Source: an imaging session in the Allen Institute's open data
# Visual interneurons answer a change with a hush, and with a 4 Hz beat once the mouse stops working

This mouse was at an early stage of learning to lick when a pattern of stripes changed. It worked well for a quarter of an hour, faltered, and then sat almost motionless for half an hour while the stripes went on changing. The inhibitory neurons of its primary visual cortex never lost track of the screen. At rest they identified the pattern as accurately as they had during the task.

In the resting mouse, each change drew a brief burst of activity and then about four seconds of suppression, concentrated in the middle of layer 2/3. This hush also appeared while the mouse ran. What grew with rest was a rhythm: after two changes in five, interneurons across the upper cortex began to pulse together four times a second. A single free reward prevented that rhythm.

## The circuit and the session

Inhibitory interneurons set how strongly and when the cortex's excitatory cells fire. Other work divides them into a few families. Parvalbumin cells inhibit cell bodies and follow local activity quickly. Somatostatin cells inhibit dendrites. VIP cells mainly inhibit other interneurons and are recruited by arousal. Layer 1 has its own interneurons, which sit among long-range inputs from the rest of the brain.

Here all these families carried the calcium indicator jGCaMP8s, so they were seen together but cannot be told apart. A two-photon microscope followed 750 active interneurons for an hour in a column 400 µm wide, at eight depths from 39 to 316 µm. The top two depths correspond roughly to layer 1, and the deepest to the border of layer 4. Each depth was sampled 9.5 times a second, at staggered moments that resolve faster events in the population. Response sizes below are percentages of baseline fluorescence, and times from a change are uncertain by a few tens of milliseconds. The neuropil, the mesh of fibres between cell bodies, is also inhibitory in this signal.

A stationary grating stayed on the screen and turned by a right angle 353 times, typically every 8 seconds. A prompt lick, called a hit, earned water. A free, half-size drop came with five changes at the start, and later with the next change after any ten misses in a row.

In the first 15 minutes the mouse hit 43 of 65 changes (66%), against 21% expected from its spontaneous licking. A hit typically took 0.48 seconds. It hit 14 of 84 in the next 15 minutes and 1 of 175 thereafter. "At rest" below refers to 166 ignored changes with no licking or wheel movement around them. No pupil measurement was available, so drowsiness is an inference from behaviour.

## 1. Half the interneurons join a 4 Hz rhythm as the mouse disengages

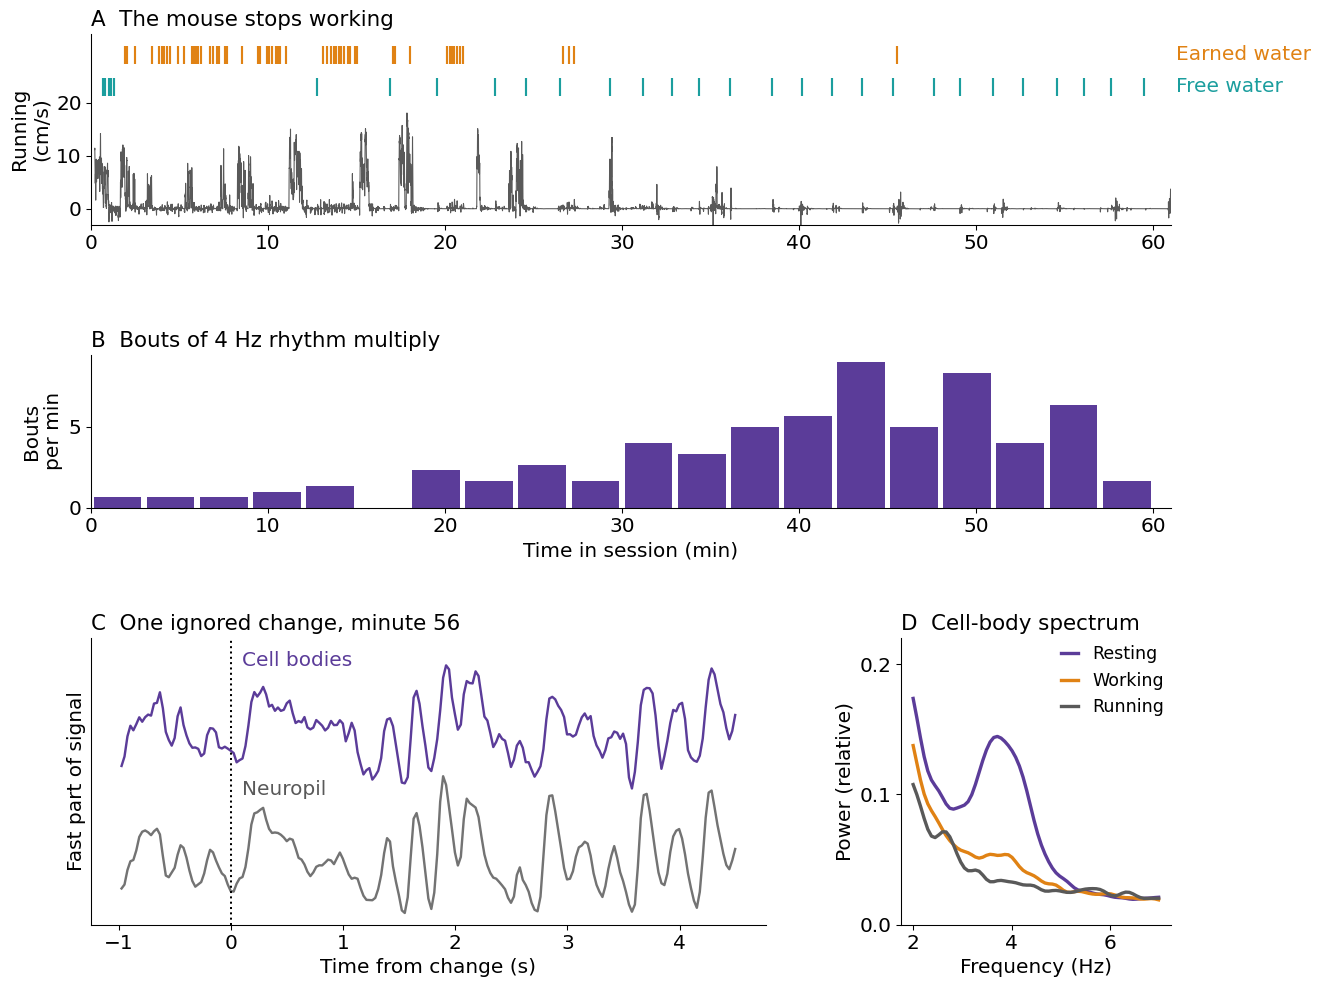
As earned rewards and running died away (A), short bouts of rhythm multiplied (B). There were 202 strong bouts lasting at least three cycles, and about twice as many if weaker ones are counted. The strong bouts had a median frequency of 3.9 Hz and a median length of 0.9 seconds; the longest lasted 3 seconds. They rose from 0.9 per minute in the first quarter of an hour to 5.3 per minute in the second half of the session, when they filled 9% of the time.

Cell bodies and neuropil pulsed together (C shows a strong example). The 3–5 Hz power of the cell bodies during late rest was 2.3 times that during work and 3.1 times that during running (D). Stillness was not the whole cause, since the neuropil rhythm in motionless periods nearly doubled between the second quarter of the session and its second half.

With all of the surrounding neuropil signal subtracted, 404 cells (54%) followed the beat in phase and only 16 in opposite phase. That count depends on how much neuropil is removed, ranging from 249 under a harsher subtraction to 572 under the standard one. Participation grew with depth, from 37% in layer 1 to 68% at the two deepest levels, although the harsher subtraction nearly erased this difference. The cells were tightly aligned: the middle half peaked within 24 ms of one another, in a cycle of about 250 ms.

Breathing can move the brain at a similar rate, and it was not measured. But movement should brighten some cells while dimming others, and these cells brightened together. The neuropil beat was also about seven times larger at 316 µm than at 39 µm, two depths imaged at the same instant, and it was weakest when the mouse ran.

Other work links a 3–5 Hz rhythm in mouse visual cortex to the visual thalamus and treats it as a relative of the human alpha rhythm (Nestvogel and McCormick, 2022). Rhythmic thalamic volleys arriving from below would explain why the beat is strongest at depth. They would also explain a modest tendency for cells that followed the beat strongly to respond strongly to a change (rank correlation about 0.3). The thalamic origin remains an inference here.

## 2. An ignored change starts the rhythm a second late, and a free reward cancels it

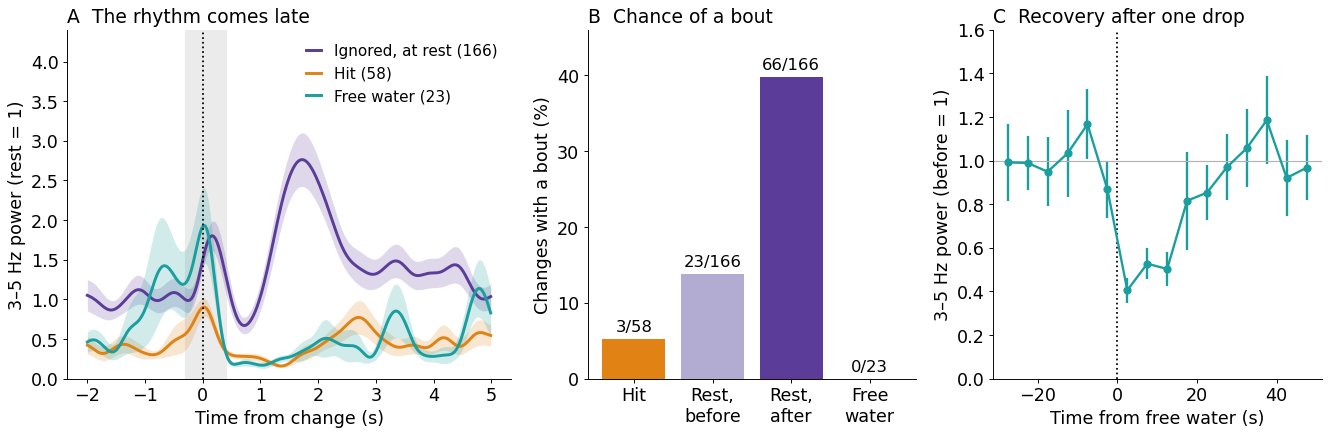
About a third of the bouts followed a change on the screen, after a surprising delay. The sharp visual response itself produces a blip of power, marked grey in A. Rhythmic power then fell to a minimum at 0.7 seconds, and peaked at 1.7 seconds at 2.8 times its earlier level. A bout began 0.5–2.5 seconds after 40% of resting changes, compared with 14% in an equal window before them and 5% after hits (B).

The change made a bout likely but did not time its beats. Across trials, the phase of the rhythm bore no detectable relation to the moment of the change. This differs from the 5 Hz oscillation that familiar gratings evoke, which follows the stimulus closely and repeats its timing from trial to trial (Gao and colleagues, 2021). Here the circuit seems to be tipped into a condition in which it starts oscillating by itself.

The free drops provided a natural test, because they arrived by rule when the mouse was ignoring the task. None of the 23 drops after minute 15 was followed by a bout, compared with 70 of all 244 ignored changes in the same period (29%; p < 0.001). Rhythmic power halved for about 15 seconds and had recovered by 30 seconds (C).

The interneurons registered the drop before the mouse licked or turned the wheel. It licked after 16 of these drops, typically 1.9 seconds after the change. On the 15 occasions when it stayed still through the first second, the cells had already brightened by 7.4% within that second, against 2.6% without water (p = 0.01). Drinking was not needed, since the rhythm was just as weak after the seven drops that drew no lick.

The likeliest mechanism is arousal, perhaps set off by the click of the water valve. Acetylcholine and noradrenaline are known to move thalamic cells out of rhythmic bursting, and reward recruits VIP cells across the cortex (Szadai and colleagues, 2022). One study, however, found a 3–5 Hz rhythm about equally likely at high and low arousal (Einstein and colleagues, 2017). This session cannot separate the click from the arrival of the drop or from unrecorded face movements. It does show that the rhythm is quickly reversible, which slow drift of the preparation would not be. Growing familiarity with the stripes could still contribute to its rise over the hour.

## 3. A new pattern suppresses the middle of layer 2/3 for four seconds

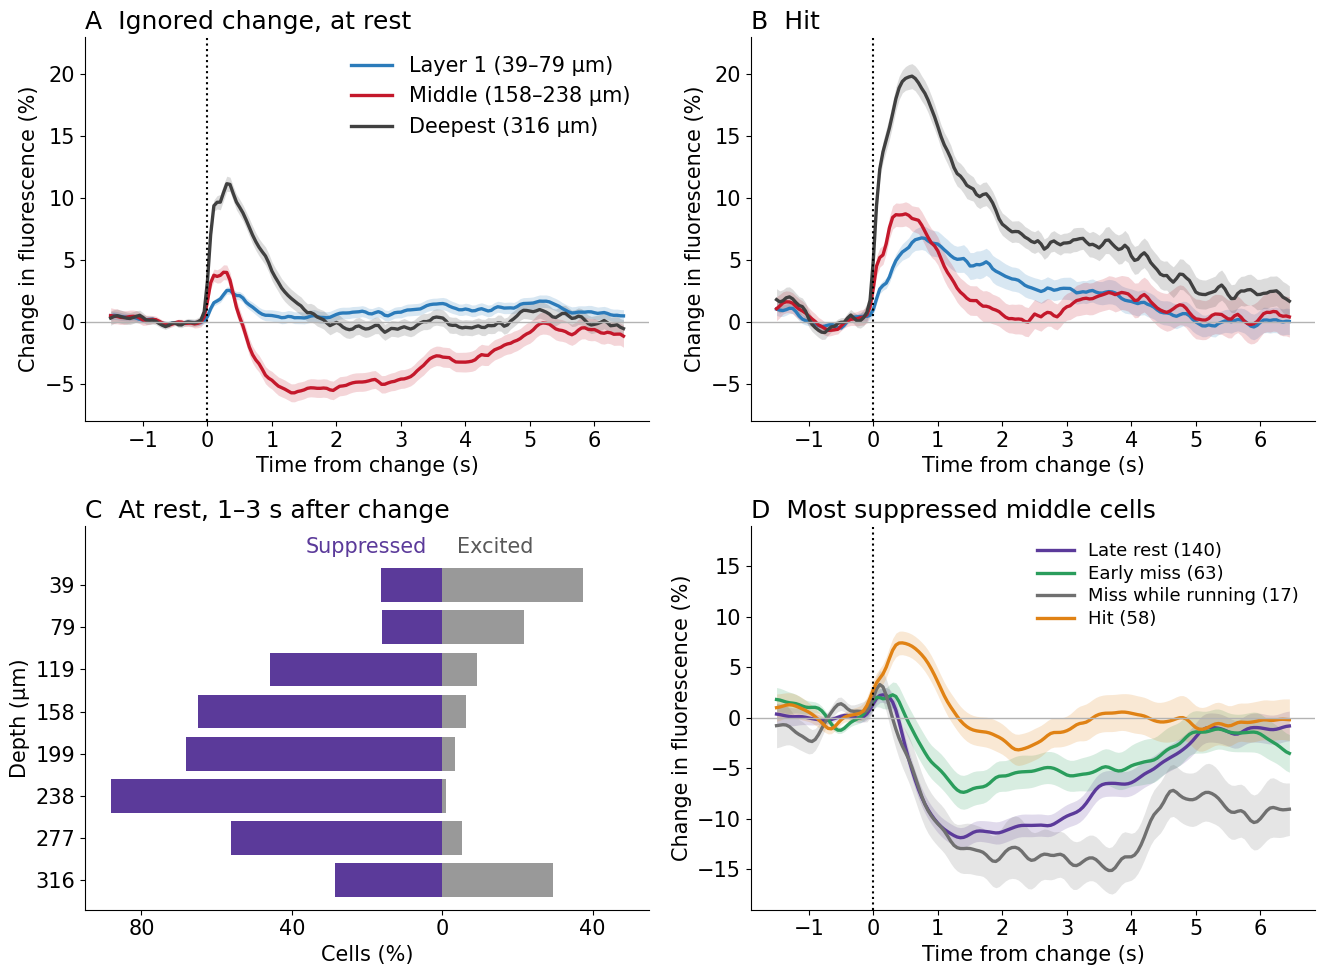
One might expect a fresh stimulus to recruit more inhibition than a stale one. At rest, for most cells between 158 and 238 µm, that held for only half a second. These cells brightened by 4% at a quarter of a second, crossed below baseline at 0.55 seconds, and reached −5.5% at 1.3 seconds. They recovered at about 5 seconds (A). The loss far outweighed the initial gain.

Between 1 and 3 seconds after the change, 370 of all 750 cells were reliably suppressed and 99 excited. Randomly chosen resting moments typically yielded no suppressed cells. The suppression formed a band (C). It affected 75% of cells at the middle depths, peaking at 88% at 238 µm, but only 16% in layer 1 and 28% at the deepest level. Layer 1 as a whole stayed slightly above baseline.

The hush followed all four gratings, and it was equally widespread when every late miss was counted regardless of movement. It survived full subtraction of the neuropil. Dilating blood vessels can dim fluorescence on this time scale, but should dim a cell and its surroundings alike, and 62% of the middle cells dimmed reliably more than their own neuropil.

Calcium events, a rough proxy for firing, fell by 29% at the middle depths while rising by 31% in layer 1. By that noisier measure only 28% of the middle cells were individually significant. Events also fell by about 20% at the deepest level, where fluorescence lingering from a large first response probably hides some suppression.

The hush is not a by-product of the rhythm. It averaged −4.5% on trials with a bout and −5.2% on trials without, an insignificant difference.

Nor does it require rest. On 17 changes missed during sustained running, the middle cells dipped by 5.2% (p = 0.03), about as much as in the motionless mouse. The quarter of them most suppressed during late rest, where they fell by 11%, fell by 13% during running (D). These cells also fell by 6% on the other misses of the restless first 27 minutes, although the middle depths as a whole then showed no dip.

Hits looked different. Fewer than one in five middle cells were suppressed, against about half in an equal number of resting trials, and their average stayed above baseline (B). The hush therefore seems to be an ordinary response to a new pattern, probably masked when the change also sets off movement and arousal.

High-contrast gratings are known to suppress many VIP cells (Millman and colleagues, 2020). VIP and parvalbumin cells also grow gradually more active during a maintained stimulus (Heintz and colleagues, 2022). One guess is that a new pattern drives deep interneurons, which inhibit those above until the drive adapts. However, the hush outlasted the average deep response by about three seconds, and it involved too many cells to be plausibly one family. A general withdrawal of excitation from layer 2/3 fits at least as well.

## 4. The first response barely depends on whether the mouse will act

Even at rest, 57% of the interneurons were excited within half a second of a change and only 3% were suppressed. The deepest level stood out: 90% of its cells responded, with an average peak of 11%, against 2.5% in layer 1. That fits the known concentration of thalamic input in and near layer 4.

The signal spread quickly. All eight depths reached half of their initial rise within about 30 ms of one another. Where two depths were scanned at the same instant, the deeper led by about 10 ms at most. No finer order can be trusted, because the remaining differences followed the order of scanning.

In the first 150 ms, the cells responded almost identically before hits and before misses of the first 27 minutes: 2.8% against 2.5%, counting only hits with licks later than 0.4 seconds. Between 150 and 300 ms the hits pulled ahead, 6.7% against 4.3%. But the wheel was already stirring, and the hits tended to come earlier in the session. The advantage was no longer reliable once prior activity, time in the session and movement were allowed for (p = 0.13).

The large response on hits therefore probably consists of an ordinary visual volley followed by signals of movement, arousal and reward. These cells give no sign that the mouse missed changes because the changes failed to reach its cortex.

## 5. Interneurons keep reporting the stripes, down to their apparent position

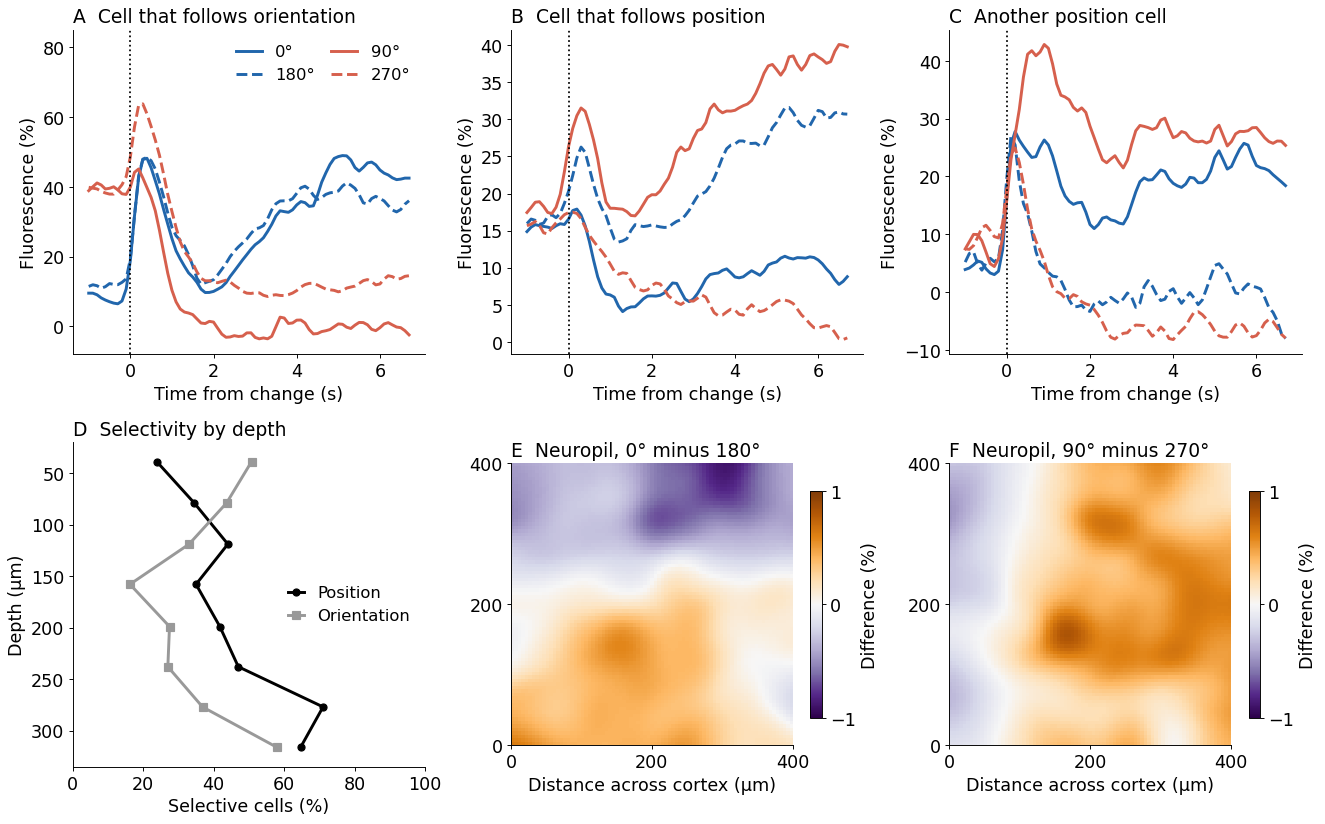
The four gratings formed two pairs, 0° with 180° and 90° with 270°. Members of a pair have the same orientation and presumably differ only in where the light and dark bars fall. The task never asked the mouse to tell them apart, and interneurons are often described as pooling their neighbours too broadly to care.

Yet 3–7 seconds after a change, 354 cells (47%) distinguished the members of at least one pair, where shuffled trials typically gave none. Either pair alone was told apart by a quarter to a third of the cells, and orientation by 274 cells (37%). Among the clearest examples, some cells followed orientation and largely ignored position (A). Others were active for one member of each pair and quiet for its partner (B and C), as expected of a cell reporting whether its patch of screen is light or dark. Several of the most selective cells separated further as they climbed out of the hush.

Position sensitivity rose from 30% of cells in layer 1 to 68% at the two deepest levels. Orientation sensitivity had a different profile, common at the top and bottom of the column and scarcest at 158 µm (D).

Six seconds after a change, the population identified which of the four gratings was present on 97% of held-out trials, where chance is about 25%. It was right on virtually every hit and resting trial. After 14 seconds of an unchanging image it was still right on 95% of 43 long presentations. Even the rhythm left the message intact, with 92% accuracy at 1.2–2.5 seconds on trials with a bout and 93% without.

The code did not carry over perfectly between states. Patterns from the first 15 minutes identified the grating in the second half of the session on 88% of trials at 6 seconds. At 1.2–2.5 seconds, when drinking and the hush differ most, they managed only 52%.

The bars also left a faint print on the tissue. In the neuropil, preference within one pair reversed along one axis of the cortex, and preference within the other reversed along an axis 97° away, give or take 40° (E and F). The differences were only about 1%, but both gradients exceeded shuffles (p < 0.01). Perpendicular bars laid on the cortical map of visual space should produce such a pattern. Cell bodies showed the same two axes weakly, and neighbours within 50 µm shared a preference only 53–60% of the time.

A probable explanation is that each interneuron receives an unequal share of light-driven and dark-driven input from a small part of the scene. Cells of opposite sign would then intermingle and largely cancel in the neuropil. Receptive fields were not mapped, so this is a guess. The persistence of the code does suggest that the eyes usually stayed steady relative to the width of a bar.

## 6. All this rides on dense, shared activity that running raises further

These interneurons were far from sparse. The median cell produced about 0.65 detectable calcium events per second. In any given second, 37% of cells had an event at rest and 67% during running. Their fluctuations were widely shared: the average pair correlated at 0.23, or 0.16 with all neuropil subtracted. The correlation barely fell with distance, from 0.24 for close neighbours to 0.22 beyond 300 µm.

Running raised activity in 79% of cells and lowered it in 1%. The median cell brightened by 17%, more than six times its initial response to a change at rest. This agrees with reports that locomotion recruits all three main interneuron families during visual stimulation (Pakan and colleagues, 2016), probably through both neuromodulators and increased local excitation.

Yet running filled only 7% of the session, almost all in the first half-hour, and wheel speed explained at most about a third of the variance in average activity. Pairs still correlated at 0.18 in the motionless mouse, so much of what the cells share has another source, perhaps unseen shifts in arousal.

## What the session suggests

In this one mouse, the inhibitory network carried two kinds of information at once. Which cells were active specified the image, down to the apparent position of its bars, whether or not the animal responded. How the whole population behaved in the following seconds depended on what the animal did. Activity was sustained when it acted. A hush showed through when it let the change pass, whether running or resting, and at rest a late rhythm often followed. Whether excitatory cells are released during that hush or fall quiet with their inhibitors is the main thing this recording cannot say.

